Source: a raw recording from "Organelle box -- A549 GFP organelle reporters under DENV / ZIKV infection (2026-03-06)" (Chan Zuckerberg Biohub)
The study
Live A549 human lung adenocarcinoma cells, each well carrying one GFP-tagged organelle marker, were imaged every 6 h in two uninfected wells, a Dengue-virus well and a Zika-virus well. The collection lets organelles be compared across these conditions.

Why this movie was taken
It is one uninfected control field (well A2) of the TOMM70 set, which has 16 control, 9 Dengue and 9 Zika fields. It was not chosen for what it shows and may be uneventful. Left: GFP-TOMM70, marking the mitochondrial outer membrane, as a maximum projection that may not span the cells' whole depth. Right: label-free phase of the same field, one plane, reconstructed from brightfield. No nuclear, membrane or infection channel is shown. Spinning-disk confocal; 0.353 µm per pixel. Only 4 frames, at 0, 6, 12 and 18 h after the first; filming began a few hours after virus was added to the infected wells. The caption lists frame 3 as black (no cells in focus), apparently the 12 h frame. Cells can move, divide or detach unseen between frames. Contrast is fixed (GFP gamma 0.7; brightest parts can saturate), with no added bleaching, drift or focus correction. Fields of one well may overlap and are not independent replicates.

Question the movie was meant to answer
Without virus, what do the mitochondrial network, cell shape and cell number look like over 18 h, and do they change?

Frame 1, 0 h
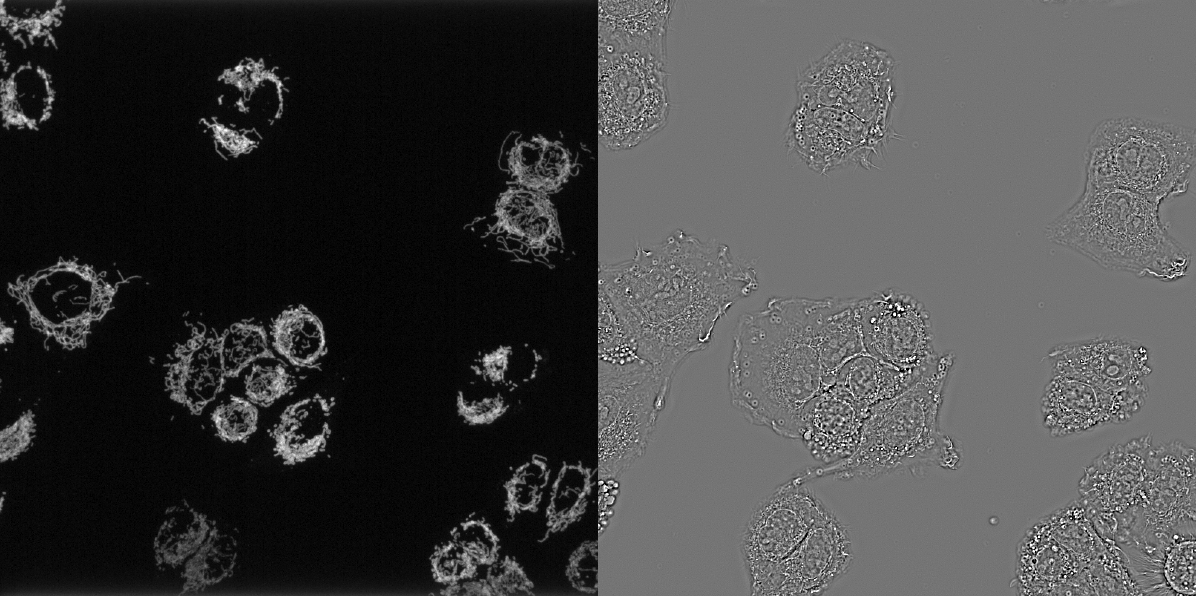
These uninfected A549 cells, a lung adenocarcinoma line, are spread and adherent, growing as pairs and small islands that cover about two fifths of the field, which leaves much bare substrate for migration and division. GFP-TOMM70 marks their mitochondrial outer membrane. TOMM70 is an import receptor that takes precursor proteins from cytosolic chaperones, and in other work it also links to MAVS antiviral signalling (PMC7583919). The tag reports where mitochondria lie and how they are shaped, not their membrane potential or respiration. Mitochondria are normally remodelled by fusion and fission and moved along microtubules, so the network's form reflects that balance. This field asks how much it drifts over 18 h without virus.

At the start, most cells hold their mitochondria as threads and short rods around the nucleus, leaving a dark oval where the nucleus sits. Threads crossing that oval probably run above or below it, flattened together by the projection. In several cells the network is gathered into a dense cap on one side, whereas the thin lamellae seen in phase hold few mitochondria. Tubules predominate, with no sign of wholesale fragmentation. The dimmer pair near the bottom may express less tagged protein or lie partly outside the imaged depth. One cell, cut by the field edge beside the lower-right cluster, has rounded up and is tethered by a fan of fine fibres, with its mitochondria in a peripheral shell. Cells entering mitosis retract their margins into such fibres (PMC9106588), so it is probably dividing, though no chromosome marker confirms this. Phase-dense granules, perhaps lipid droplets or vesicles, crowd some cells, but most look intact and well attached.

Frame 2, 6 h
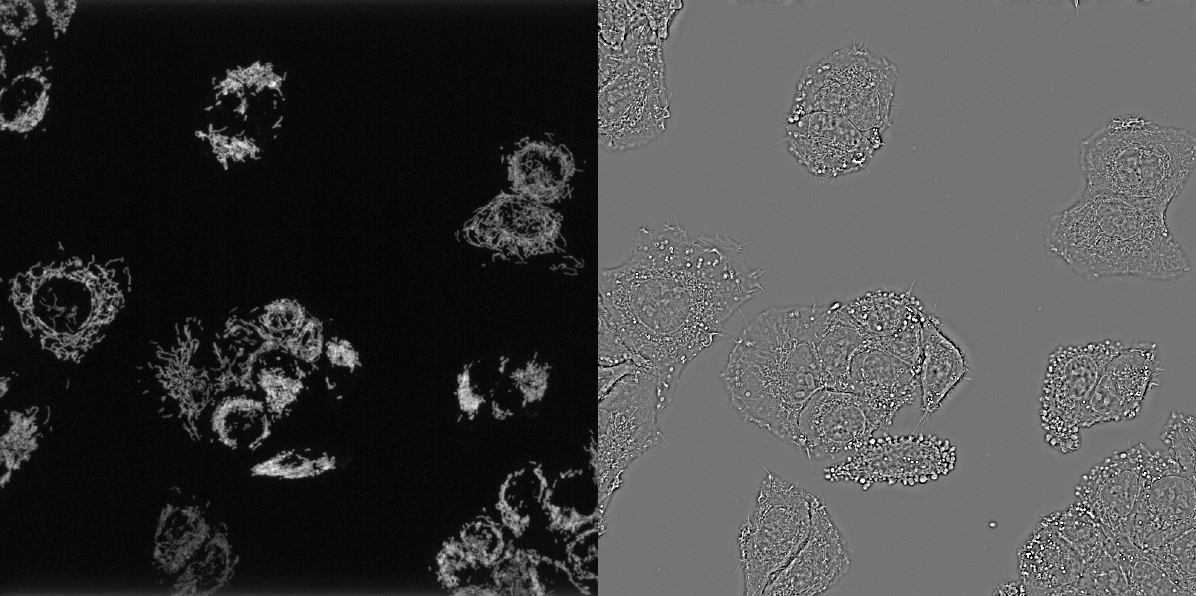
The central island has rearranged most over these 6 h, while mitochondria across the field remain mainly tubular. Its cells have changed neighbours, and an elongated cell now lies along its lower margin, with mitochondria packed along its long axis. It probably migrated out of the island, but its identity cannot be traced across the gap. Round beads stud that cell's outline, and also rim the right-hand pair and the lower-right cluster. They protrude beyond the cell edge and hold no visible mitochondria, so surface blebs fit better than internal droplets. The island now holds about eight cells including the elongated one, against six before. Two small, adjacent mitochondrial rings lie where one larger ring did, beside a similar group of bright droplets, so its cell probably divided, although crowding or arrival remain possible. The rounded, fibre-tethered cell at the field edge is gone and flat cells fill its place, as expected if it finished mitosis and respread.

In the pair to the island's right, the dense mitochondrial caps now lie at opposite outer ends with the nuclei between them. The cells probably rotated, carrying their microtubule-organised networks with them. In the upper-right pair, the lower cell has spread where its edge was concave, and a few threads now reach that lamella, so thin regions are not closed to mitochondria. The bottom pair is still dim.

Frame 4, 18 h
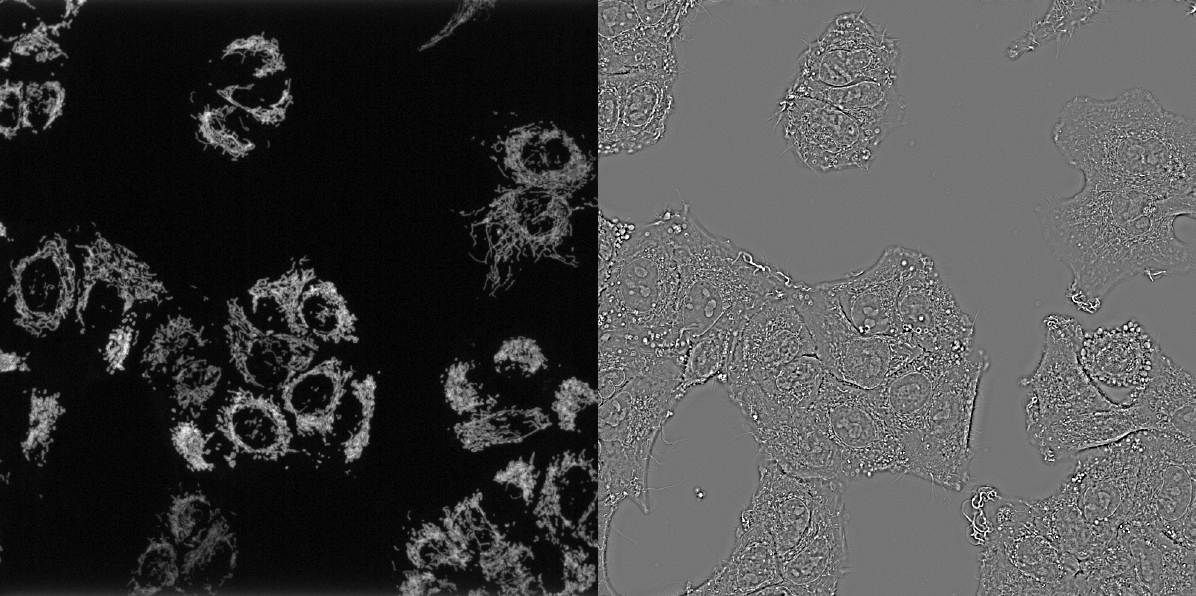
The uninfected cells have kept spreading and multiplying: over this 12 h gap they went from covering a little under half of the field to almost three fifths, and from roughly 31 to 41 distinguishable cells, edge-cut ones included. The central island has joined the cells to its left in a continuous, flatter sheet and now touches the bottom group, while the right-hand cells meet the lower-right cluster. The rise is spread across the field. The upper pair is now three cells, each with its own nucleus and network; two matched networks lie side by side at the upper-left edge; and the dim bottom pair has become three similarly dim cells. Division is the likeliest source, since daughters would inherit low expression, but none is seen in progress here and arrivals remain possible. The bottom cells' persistent dimness favours low tagged-protein expression over a depth effect. The bead-edged elongated cell is no longer recognisable; it may have spread into the island or left.

Mitochondria still mostly form perinuclear tubules, with shorter rods and bead-like pieces in some cells, notably a small, bright one at the new junction. This suggests local variation in fission, fusion or crowding, not field-wide fragmentation. In the upper-right pair, threads in the lower cell now reach about 33 µm from its nuclear centre, against 27 µm at 6 h, probably along microtubules. To the right, a rounded, bead-rimmed cell nestles against a spread neighbour; whether it is stressed or merely poorly spread is unclear.

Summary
TOMM70 sits in the mitochondrial outer membrane, so its GFP tag reports where mitochondria lie and how they are shaped. That form normally depends on fusion, fission and microtubule transport, none of which is directly measured here. At 0 h, these uninfected A549 cells formed pairs and small islands, with mainly tubular mitochondria around the nuclei or gathered into caps beside them; one rounded, fibre-tethered cell at the field edge was probably in mitosis. By 6 h flat cells had taken its place, the central island's cells had changed neighbours and risen from six to about eight, and caps in the right-hand pair had moved to opposite outer ends, probably as the cells turned. By 18 h the island had joined its left-hand neighbours in a flatter sheet. The upper pair and the dim bottom pair had each become three cells, the large left-hand ring had given way to two main networks, and an elongated cell had appeared at the top edge. Division and migration probably both contributed. Networks followed spreading and crowding: threads reached farther into one spreading cell, while some small or marginal cells held compact rods and beads.

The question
The movie answers this largely for one field. Without virus, mitochondria stayed mostly tubular and perinuclear at 0, 6 and 18 h, with cell-to-cell variation but no field-wide fragmentation or collapse: pieces under about 3 µm made up only 3, 4 and 5% of traced network length, although overlapping threads make this approximate. Cell shape changed clearly: rearrangement shows at 6 h, and spreading and island merging at 18 h, as cover rose from about 40 to 44 to 59% of the field. Cell number rose from roughly 27 to 31 to 41 by hand count. That growth fits the roughly 24 h doubling reported for untreated A549 cells (PMC7781920), but cells cross the field edges and no nuclear marker supports an exact count. The 12 h frame is unusable, so events within that gap are unresolved. Two other uninfected fields, one from each control well, also filled in while keeping tubular networks, but this movie cannot show how infection differs. It warns that spreading and crowding alone can alter mitochondrial layout.

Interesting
1. Mitochondria take opposite sides in different pairs. In the upper pair they favour the outer ends, away from the cell contact, at 0 and 6 h, whereas in the dim bottom pair about two thirds to three quarters of the signal lies on the contact side. Contact therefore does not impose one orientation; centrosome position, migration or recent division may decide it, cause uncertain. Frequent imaging with centrosome and microtubule markers, plus contact disruption, would test this.

2. The bottom group stays dim from 0 to 18 h while its cell number rises, though cells just above it are about two to three times brighter. This suggests inherited low reporter expression within a clone; moderately likely. Lineage tracking, with antibody staining for total TOMM70 and GFP, would separate it from arrivals or low mitochondrial mass.

3. Round beads rim the elongated cell, the right-hand pair and the lower-right cluster at 6 h, and a rounded cell at 18 h. They protrude past the cell edge, lack mitochondria and also occur in other uninfected fields, so they are probably surface blebs and not a sign of infection; droplets or vacuoles are not excluded. Lipid, lysosome and membrane dyes, with a cell-death marker and faster imaging, would distinguish storage from stress or temporary rounding.

